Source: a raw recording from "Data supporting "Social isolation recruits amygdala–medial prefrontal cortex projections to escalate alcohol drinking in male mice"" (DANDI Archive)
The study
The authors image neurons of the basolateral amygdala or medial prefrontal cortex in male mice with a head-mounted miniscope, before or during social isolation, in cued drinking and resident-intruder tasks. They ask how isolation and the amygdala-prefrontal pathway affect drinking and neural responses to alcohol and social contact.

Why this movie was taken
It is one trial (2 of 30) of a 15% alcohol versus water session before isolation, one of many recordings and not chosen for its content. Freely moving male mouse Cohort13b-M2-3; prelimbic cortex, one-photon imaging through a GRIN lens. GCaMP7f brightens when a neuron is active. Left: background-filtered fluorescence. Right: the same minus each pixel's 25th percentile in the clip (a difference, not dF/F; dark means below baseline). 200 frames, about 0.3 s apart, 0-59.7 s; each averages 3 raw frames, so brief events are blurred. No motion or bleaching correction was added for this clip. Fixed contrast; scale not recorded; picture may be rotated or mirrored. Cue light at 9.8 s signals about a minute of access to water only. Five alcohol licks are logged at 43.4-43.8 s, although only water was offered (unexplained); no water licks. No optogenetic stimulation is mentioned.

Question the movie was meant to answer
Does activity in the imaged prefrontal field change around the cue or the logged licks, and if so where and when?

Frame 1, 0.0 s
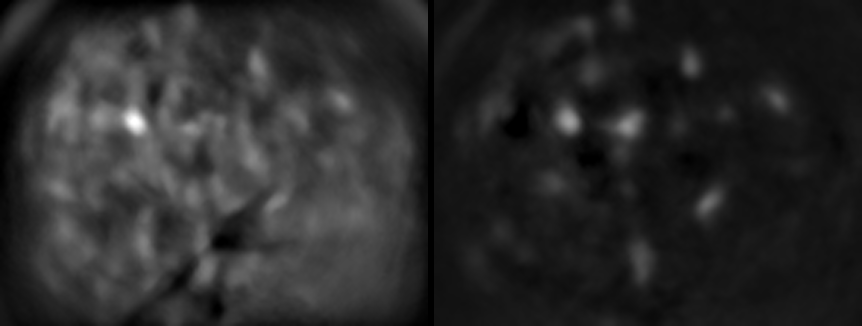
Neurons of the prelimbic cortex, a medial prefrontal area that in other work helps link cues to reward seeking, lie beneath the GRIN lens in an awake mouse. When one of these cells fires, calcium enters through voltage-gated channels and binds GCaMP7f, which brightens and then fades over roughly a second or less as calcium is pumped out and the indicator releases it. The signal therefore reports recent spiking, smoothed further here by frame averaging. The dark, branching gap low in the field is probably a blood vessel, which absorbs light and contains no indicator.

The trial asks whether this population changes its firing when the light announces water, or around the later licks. Ten seconds before the cue, the network is already active but sparsely so: about six or seven scattered, soma-sized spots stand above their own baseline, the strongest being two near neighbours in the close-up, while most of the field stays near baseline. This probably reflects ongoing activity tied to the animal's movement or internal state, and it sets the comparison for any cue response. The few patches below baseline could be cells that are quieter than usual, but small tissue shifts under the lens could produce them too, especially beside bright cells.

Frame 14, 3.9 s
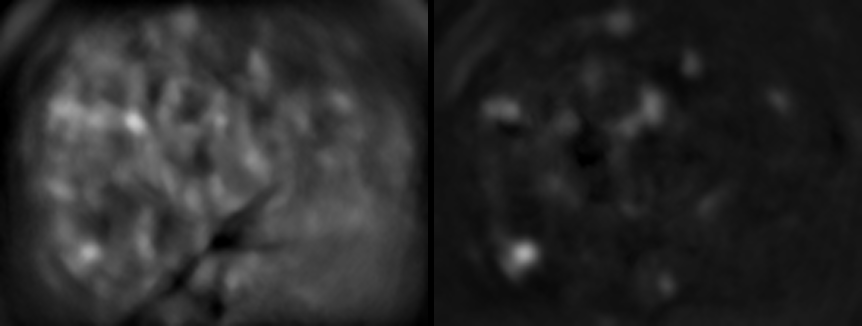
The active set turns over before any cue: cells that were firing wind down while others start, with no field-wide rise. The two bright neighbours fade gradually; by 3.9 s the left one keeps about a quarter of its rise above baseline and the right one nearly half. That is slower than the second or so I gave for GCaMP7f decay, so these cells probably tapered off through a train of spikes, or had been heavily calcium-loaded.

Meanwhile a cell below them peaks near 0.6 s and fades, one at the field's edge switches on by 1.2 s, and a central cell beyond the right neighbour starts near 0.9 s, dips, and rises again by 3.9 s, as a second burst would. A previously quiet cell far from these appears by 2.7 s and is still climbing at 3.9 s; a rise this long suggests repeated firing rather than one spike.

The below-baseline patch beside the edge cell shrinks as signal spreads into it, while the vessel stays put. This favours a quiet cell resuming firing over tissue shift, though overlapping light from neighbours could contribute. Such staggered turnover means a few cells changing after the cue will not by itself show a response.

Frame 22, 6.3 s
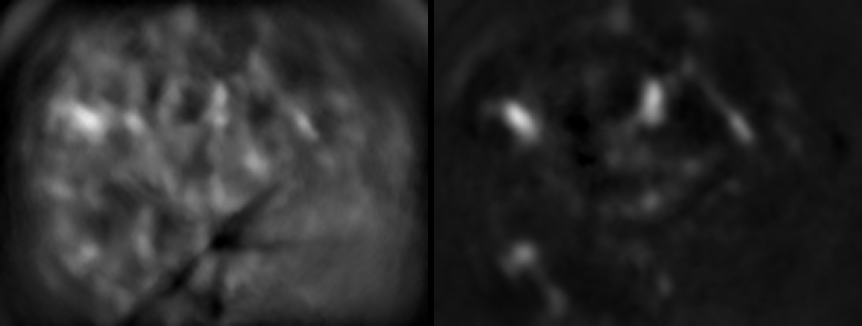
Activity hands over again, still before the cue. The lower cell that was climbing at 3.9 s fades steadily, while the edge pair and a central cell brighten, so their firing is outpacing calcium clearance. The edge signal now peaks where the below-baseline patch lay, which supports a quiet neighbour having started to fire.

A thin, straight process appears faintly by 4.8 s and is brightest at 6.3 s, ending in a thicker segment. It is probably a dendrite carrying calcium, perhaps with its soma at the thicker end; in other work, spikes travelling back into dendrites open calcium channels there.

One caution: the vessel's margin drops below baseline from about 4.8 to 5.4 s, then largely recovers, so it no longer stays put. Brief tissue movement or vessel widening could explain this, and could account for some faint signals beside it. The process keeps brightening as the vessel recovers, favouring real activity there.

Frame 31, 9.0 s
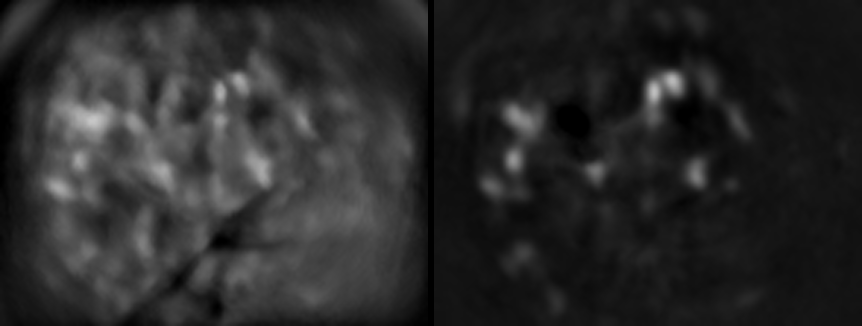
The population hands over once more before the cue. The edge pair stops outpacing calcium clearance and fades after about 6.6 s, and the process dims, its thin part first, as expected if calcium clears faster from a thin dendrite than from a thicker segment or soma.

Meanwhile other cells start firing in sequence. A neighbour joins the central cell at about 7.2 s and nearly matches it by 8.4 s, while signal appears in cells below the edge pair. A cell near the vessel's tip strengthens from about 7.8 s, and an isolated one is clear only at 9.0 s. The neighbouring starts could reflect shared input or simply chance.

A patch beside the edge pair falls further below baseline while that pair fades, so it is probably a cell going quiet rather than a filtering halo. The dark patch beside the brightening central pair could be such a halo.

These rises precede the 9.8 s cue, so any continuation past it should not be counted as a response.

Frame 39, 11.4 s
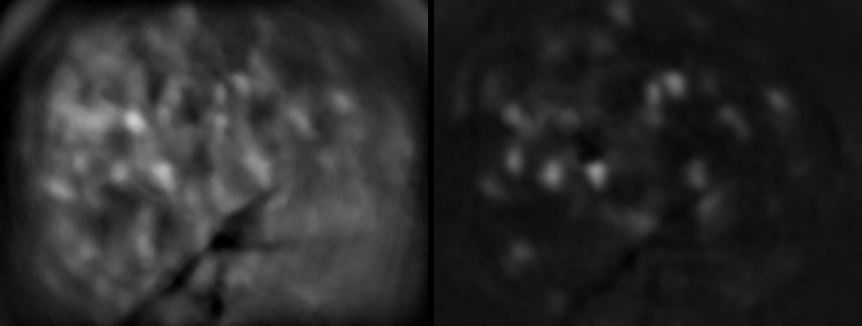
A few cells brighten around the cue, but the population shows no field-wide rise. One round cell is barely visible at 9.3 s, already rising at 9.6 s and brightest near 10.8 s; its start precedes the cue, so the light cannot have triggered it. A cell near the vessel's tip also starts by 9.6 s. The round cell's triangular neighbour, already active at 9.0 s, gains signal again between 9.9 and 10.5 s, a timing that better fits the cue. A cell far across the field brightens in steps to 11.4 s. Meanwhile the central pair and the cells around the edge fade, so summed activity falls slightly.

The below-baseline patch beside the edge pair reverses just after the cue. In the filtered image its signal starts to climb at 9.9–10.2 s, and a bright soma-sized spot stands there by 11.4 s. It lies where the left of the two bright neighbours fired at 0 s, and it had fallen by far more than the faint dark halo that filtering leaves around bright cells. A neuron that was active, then quiet, has therefore resumed firing, and its onset is among the changes that best fit a cue response, though chance remains possible.

The vessel's margin darkens again by 11.1 s, so the faint glow beside it may reflect tissue movement or vessel widening.

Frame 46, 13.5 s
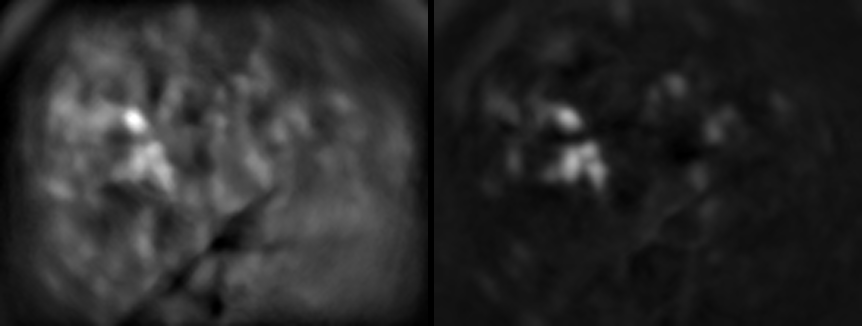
A tight group of neighbouring neurons now fires together while much of the remaining population winds down, so activity concentrates instead of rising field-wide. An oval cell climbs steadily from 11.4 to 13.5 s; it is the neuron of the refilled patch, so its climb began at about 10 s. Below it, a cell appears between the round and triangular ones by about 11.7 s, and another replaces the below-baseline patch above the triangular cell by 12.6 s, probably a quiet neuron starting to fire. The triangular cell dips, then brightens again, as a second burst would, while the round one fades.

This overlap suggests shared input, but the starts are staggered over 2–3 s and scattered light between adjacent cells exaggerates the synchrony. Only the oval cell's start falls close to the cue; the others join about 2 s or more later, late for a direct light response. Movement or preparation to approach the spout is a guess, and chance remains possible.

The vessel's margin goes from below to slightly above baseline, so tissue probably shifted. That may distort cell outlines, but hardly explains several adjacent cells brightening steadily while others dim.

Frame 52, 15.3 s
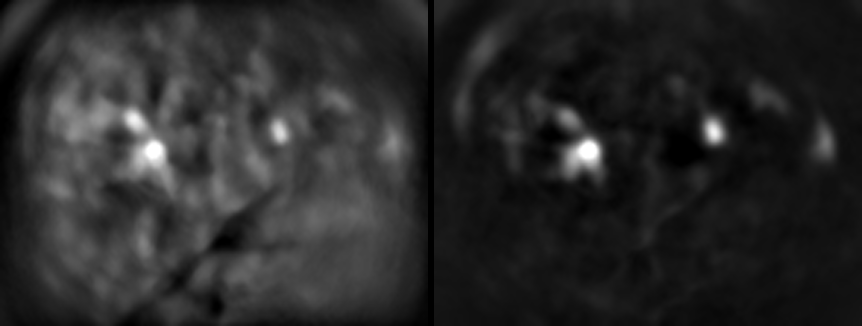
The tight group stops acting together: one neuron keeps raising its signal while its neighbours wind down. The cell that replaced the below-baseline patch climbs from 13.5 s until it saturates the display from about 14.4 s, so its true peak is hidden. The oval cell, the triangular cell and the fourth all fade, the oval one only after about 14.1 s. This divergence weakens the shared-input idea, or suggests the input was brief and only one cell kept spiking.

Far across the field, a second cell strengthens steadily from about 13.2 s to 15.3 s, so coactivity is not confined to neighbours. The patch beside it darkens in step with this rise, as a filtering halo would; halos around other bright cells here are large enough to explain about half of the fall, so a quieter cell may contribute the rest.

Signals also grow at opposite margins of the field from about 14.1 s. The long crescent at one margin looks more like tissue movement under the lens than a soma, which makes the compact spot opposite uncertain too. At 4–5 s after the cue, these changes remain selective and are not clearly cue-driven.

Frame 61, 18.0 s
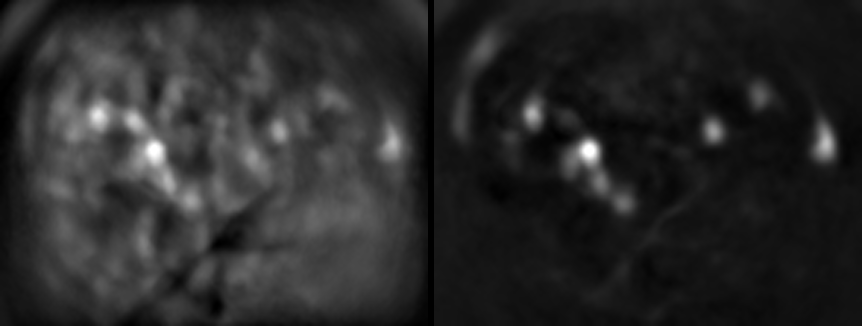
The active set keeps moving from cell to cell, now 6–8 s after the cue and still without a field-wide rise. The oval neuron winds down and the triangular one levels off. The saturated neuron's clipped core is largest near 15.9 s and shrinks from then on, so its main burst is over and slow calcium clearance, perhaps with a little further spiking, keeps it bright. Below it, one neighbour strengthens from about 16.2 s and a second, previously silent, appears at 17.4 s and brightens by 18.0 s. Separate soma-sized spots with staggered starts favour individual neurons over one dendrite. Another cell beyond the oval one climbs from about 16.2 s.

Far across the field, the bright cell fades as the dark patch beside it refills. A soma-sized spot emerges there in the filtered image, so a quiet neuron probably resumed firing, though a shrinking halo contributes.

The marginal spot keeps brightening while the opposite crescent barely changes, making real activity likelier there. The thin line beside the vessel still suits tissue shift.

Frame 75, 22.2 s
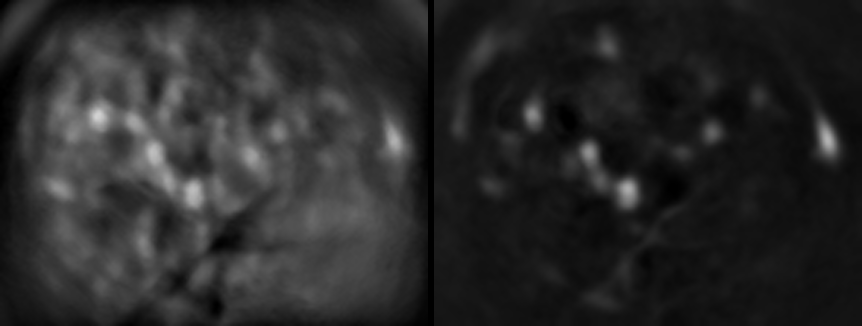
Firing passes to new neurons again, 8 to 12 s after the cue, with no population-wide rise. The saturated neuron fades over seconds as calcium is cleared. The cells just below it brighten again at about 20.4 s before fading, so at least one of them probably fired a fresh burst. At the chain's lower end, signal strengthens after 20.7 s while its centre shifts away from the spot seen at 18.0 s. The fading neuron stays put, so a second, overlapping cell has probably taken over.

Where the oval cell glowed faintly, signal falls below baseline by about 21 s, probably because it stopped firing. A patch long below baseline reverses between 20.7 and 22.2 s and becomes a soma-sized spot, fitting a quiet neuron that resumed spiking. Another cell appears near the top by 21.6 s.

The vessel line vanishes abruptly at 19.8–20.1 s and returns by 20.4 s, the sharpest field-wide disturbance so far. A central spot doubles its signal in exactly those two frames and drops back with them, so tissue shift explains it better than a burst. The marginal spot has stretched into a streak, making my reading of real activity there less certain.

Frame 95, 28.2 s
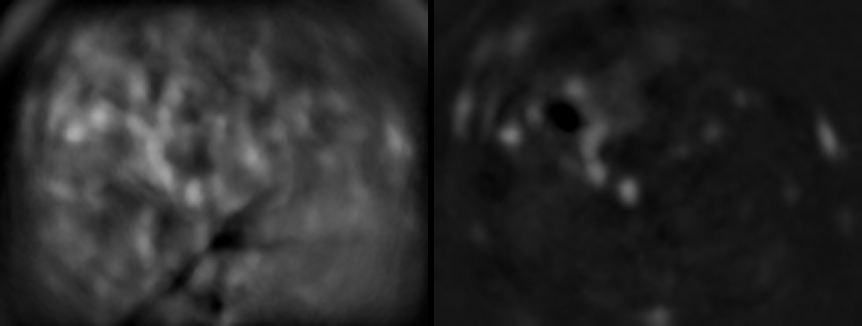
Activity mostly subsides across the field 12 to 18 s after the cue, before any logged lick. The lowest cell of the chain peaks near 23.1 s and then fades, as does the neuron at the other side of the dark patch, so firing in both has slowed enough for calcium clearance to win. The marginal streak weakens too.

A few cells go against this trend. The triangular neuron of the chain brightens abruptly near 23.4 s and again near 25.8 s, each time decaying within a second or two, so it fires in separate bursts. A neuron beside the fading one is faint at 25.2 s, clear by 26.1 s and brightest near 26.7 s. Signal at the chain's upper end extends into a curved arm, perhaps a dendrite or overlapping cells, and a spot emerges beyond the dark patch by 28.2 s.

That patch, the site of the oval neuron, keeps darkening while its bright neighbours fade. Halos should weaken as their source does, so this is a neuron falling quiet; it was active for so much of the clip that its resting level looks dark.

The vessel line and ripples near the margin return at 26.1 s, so tissue probably shifted just as the neuron and arm appeared. Both outlast the line, favouring real firing, less securely for the arm.

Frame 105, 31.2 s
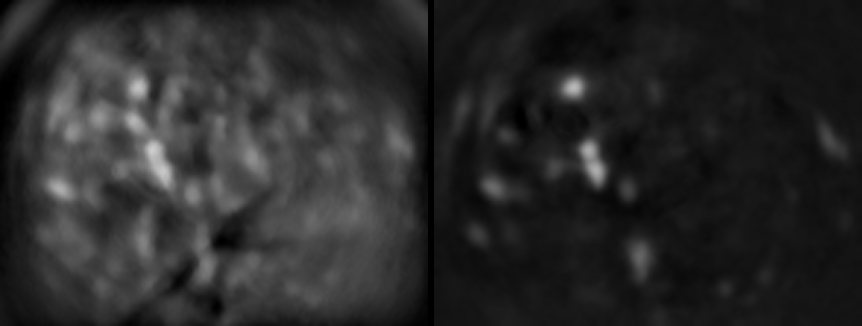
Firing picks up again after the lull, 19 to 21 s after the cue and 12 s before any logged lick, but only in selected neurons. Two touching cells in the chain brighten together between 29.7 and 30.3 s and then hold, as shared input or scattered light between them could produce. The cell beyond the dark patch reaches a first peak near 28.8 s, slips back, then brightens sharply by 31.2 s, probably with a new burst. Two cells near the margin start separately, near 28.8 and 29.7 s, while older active cells keep fading.

The dark patch refills from about 29.1 s and is near baseline by 30.3 s, with a soma-sized spot in the filtered image, so the paused oval neuron has probably resumed firing. The curved arm fades as this happens. Filtering leaves dark rims around bright cells rather than bright ones, so the arm is not a halo; overlapping cells or a dendrite remain possible.

A compact signal appears at the vessel's edge by 29.4 s, and a second one enlarges it abruptly by 31.2 s. Two firing cells would explain this; a sideways tissue shift as small as those seen here would change the light there by much less.

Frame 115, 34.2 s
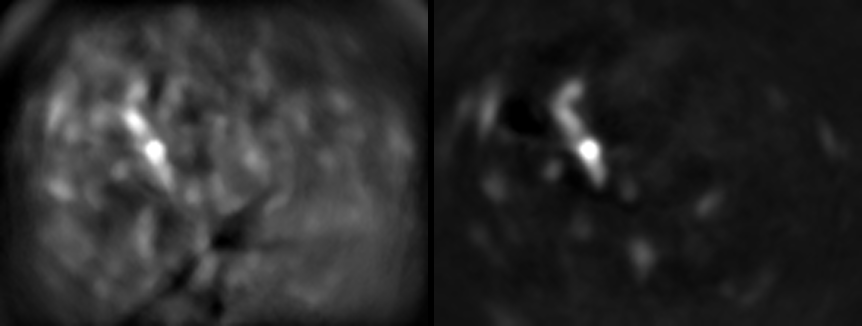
A small group of neighbouring neurons raises its firing 22 to 24 s after the cue and 9 s before the logged licks, while most of the field stays near baseline. The two touching cells separate: the upper one brightens sharply between 32.7 and 33.3 s and saturates the display from about 33.6 s, probably a strong burst, while the lower one fades after one last rise near 32.4–32.7 s. Such divergence argues against scattered light alone explaining their earlier joint rise.

Above them the oval neuron emerges at about 32.1 s and strengthens as the cell beyond it fades. The two are distinct at 32.7 s, then merge into a hook, so the hook is overlapping cells rather than one dendrite. It bends away from where the earlier curved arm lay and does not settle what that arm was. The adjacent patch falls further below baseline, through a pausing neuron, a filtering halo or both.

A small cell beside the chain peaks around 33 s, and one far across the field appears by 33.6 s. The vessel-edge signal dips near 32.1–32.7 s alongside a shifting vessel margin, so tissue movement may contribute there.

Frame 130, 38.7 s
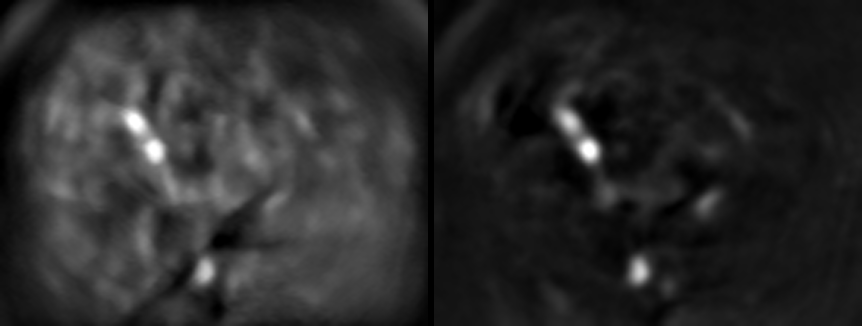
Firing narrows to a few neurons 24 to 29 s after the cue, with the first logged lick still almost 5 s away. The saturated neuron's clipped core grows until about 35.7 s and then shrinks, so it spiked strongly for about 2 s; afterwards slow calcium clearance could keep it bright without much further firing. Its lower partner fades, while the oval neuron, next up the chain, keeps brightening until about 36.6 s and then stays high. A small cell on the chain's other side flashes near 34.8 s and declines, and the uppermost cell of the hook winds down.

Farther away, the cell near the vessel's tip strengthens until about 37.8 s. Across the vessel, the older edge signal is nearly gone by 37.2 s, then a compact spot starts about a cell's width away by 37.8 s and is bright at 38.7 s, so it is probably a different neuron beginning a burst.

Ripples at 38.7 s point to tissue movement, but this neuron brightened before they appeared, favouring real firing. The thin, straight process last seen near 9 s also lights up again from 38.4 s, with the vessel displaced much as it was near 5 s, so either its calcium rose again or tissue shift brought it back into focus.

The edge neuron's onset precedes the licks, so later brightness there cannot be counted as a lick response.

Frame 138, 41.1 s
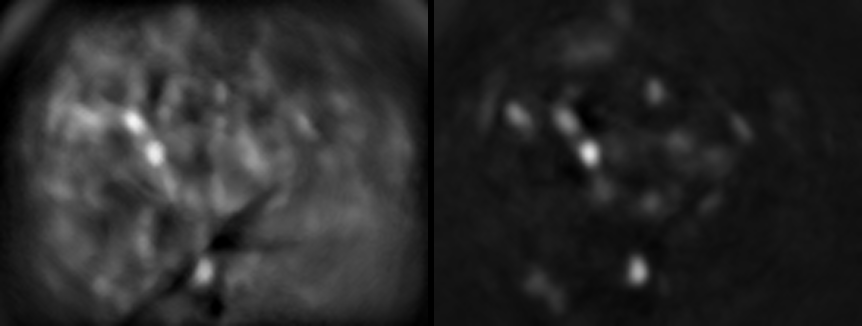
Firing spreads from the few dominant neurons to several modestly active ones 29 to 31 s after the cue, still more than 2 s before the first logged lick. The long-active chain neuron's clipped core shrinks and its upper partner fades, as calcium clearance overtakes their firing. The cell near the vessel's tip also winds down.

The ripples largely vanish between 39.6 and 39.9 s, and the below-baseline patch beside the chain shrinks abruptly with them, so tissue movement probably contributed to its darkness. The thin process does not go with them: it peaks near 39.3 s and then fades smoothly to little over half by 41.1 s, as calcium clearance would make it, which favours real activity in that process. A compact spot grows in the shrinking patch from 40.2 to 41.1 s, favouring neurons that really resumed firing. An isolated cell across from the chain also starts near 40.2 s and is clear by 40.8 s.

The vessel-edge neuron keeps its place and shape as the ripples end, strengthening the case for a real burst, and dims by 40.8 s. Anticipation of licking could underlie the new starts, but similar turnover has occurred throughout.

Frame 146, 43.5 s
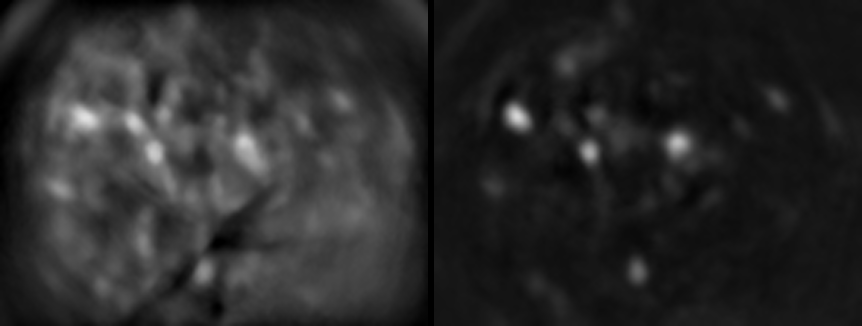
Several separate neurons raise their firing in the last 2–3 s before the first logged lick. The compact cell that began beside the chain at 40.2 s keeps brightening until about 42.6 s and then holds, while a central cell, faint at 41.1 s, climbs until about 43.2 s. Then three more start in the same 0.3 s step, at 42.9 s, half a second before the first lick: one in the dark patch beside the upper partner, one above it and one near the margin. They lie far enough apart to rule out scattered light from one to another, so shared input is possible, as is chance. Approach to the spout or preparation to lick could drive them, but the animal's behaviour is not visible here.

Meanwhile the long-active chain neuron, its upper partner, the vessel-edge neuron and the isolated cell all fade. A far cell becomes clear by 42.6 s. The dark patch where one of the three appears may have been partly a halo of the bright chain beside it.

The vessel's margin falls below baseline at about 42.0–42.6 s, so tissue or the vessel shifted; the first two rises began earlier, and the three later ones keep growing after the margin recovers. Because all these onsets precede the licks, they cannot be lick responses.

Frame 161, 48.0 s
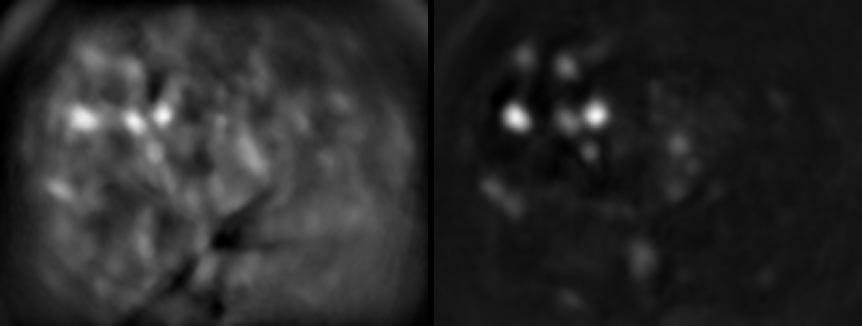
The prelimbic population shows no field-wide rise with the lick bout; a few neurons increase firing while others subside. The three cells that started at 42.9 s rise straight through the licks. The one above the former dark patch peaks near 45.6 s and the marginal one near 45.0 s before fading, while the third climbs to near saturation at 47.4–48.0 s. Because all three began half a second before the first lick, and rise long after the 0.4 s bout, they are not responses to it; sustained spiking linked to approach or later behaviour is possible, and so is chance.

The change that does follow the licks is smaller. The central cell and the far cell, both fading, brighten again together at 44.7–45.0 s, about 1.3 s after the first lick, then subside. Similar rebounds occur without licks.

Another set starts together at 46.5 s: the compact neuron brightens strongly, with a cell beside the climbing neuron and one nearer the top. They suggest shared input, but some 3 s after the licks this is late for a direct response. The vessel's margin darkens at that moment, suggesting tissue shift, yet these cells keep brightening for about a second. Meanwhile the chain cells fade.

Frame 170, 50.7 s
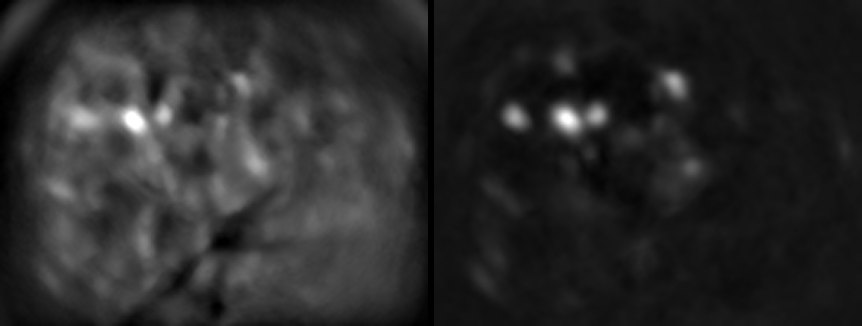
Firing passes from two bright neurons to the cell between them, 5 to 7 s after the logged licks and again without a field-wide rise. The outer two, including the one that had climbed since before the bout, fade steadily as calcium clearance overtakes their firing. The middle neuron, the oval cell again, is already at nearly half its peak at 48.0 s, holds there until about 48.6 s, then climbs and saturates the display by about 50.4 s. Because it rises while both neighbours fall, scattered light cannot explain it; a second, stronger train of spikes probably does. Competition through local inhibition could produce such a handover, but the middle cell first rose at 46.5 s alongside one of those neighbours, which fits independent turnover at least as well.

Farther across the field, another neuron appears by 48.9 s and strengthens through 50.4 s, and one below it brightens modestly by 50.7 s. These starts are too late for a direct lick response, though behaviour after the bout could drive them.

The neurons that rose around the bout keep fading. New faint streaks at opposite margins by 50.4–50.7 s suggest tissue movement more than firing.

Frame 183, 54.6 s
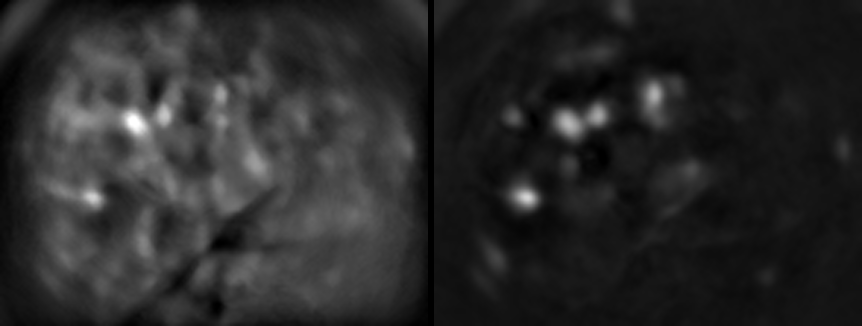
Firing moves to new neurons 8 to 11 s after the logged licks, again without a field-wide rise. The saturated middle neuron and its outer neighbour decline, so their spiking no longer keeps pace with calcium clearance. The inner neighbour also fades, then brightens slightly from 54.0 s, perhaps with renewed firing.

A separate neuron toward the margin switches on by 51.9 s and nears its brightest by 53.4 s, holding with a small dip, as repeated bursts would. A thin streak tapers from it in the filtered image, but this lies where the marginal cell active around the licks sat, and it keeps dimming while the new soma brightens. Residual light from that older cell explains it better than a dendrite filling with calcium.

Across the field, the neuron that strengthened earlier fades while one beside it appears by 51.9 s and climbs to 54.6 s. Signal below that cell from 53.4 s could be an overlapping neuron or its dendrite. This resembles the previous handover, but independent turnover still suffices.

The vessel line returns at 54.6 s as a dark patch deepens, so tissue shift may contribute there; the main rises began earlier. None times with the licks.

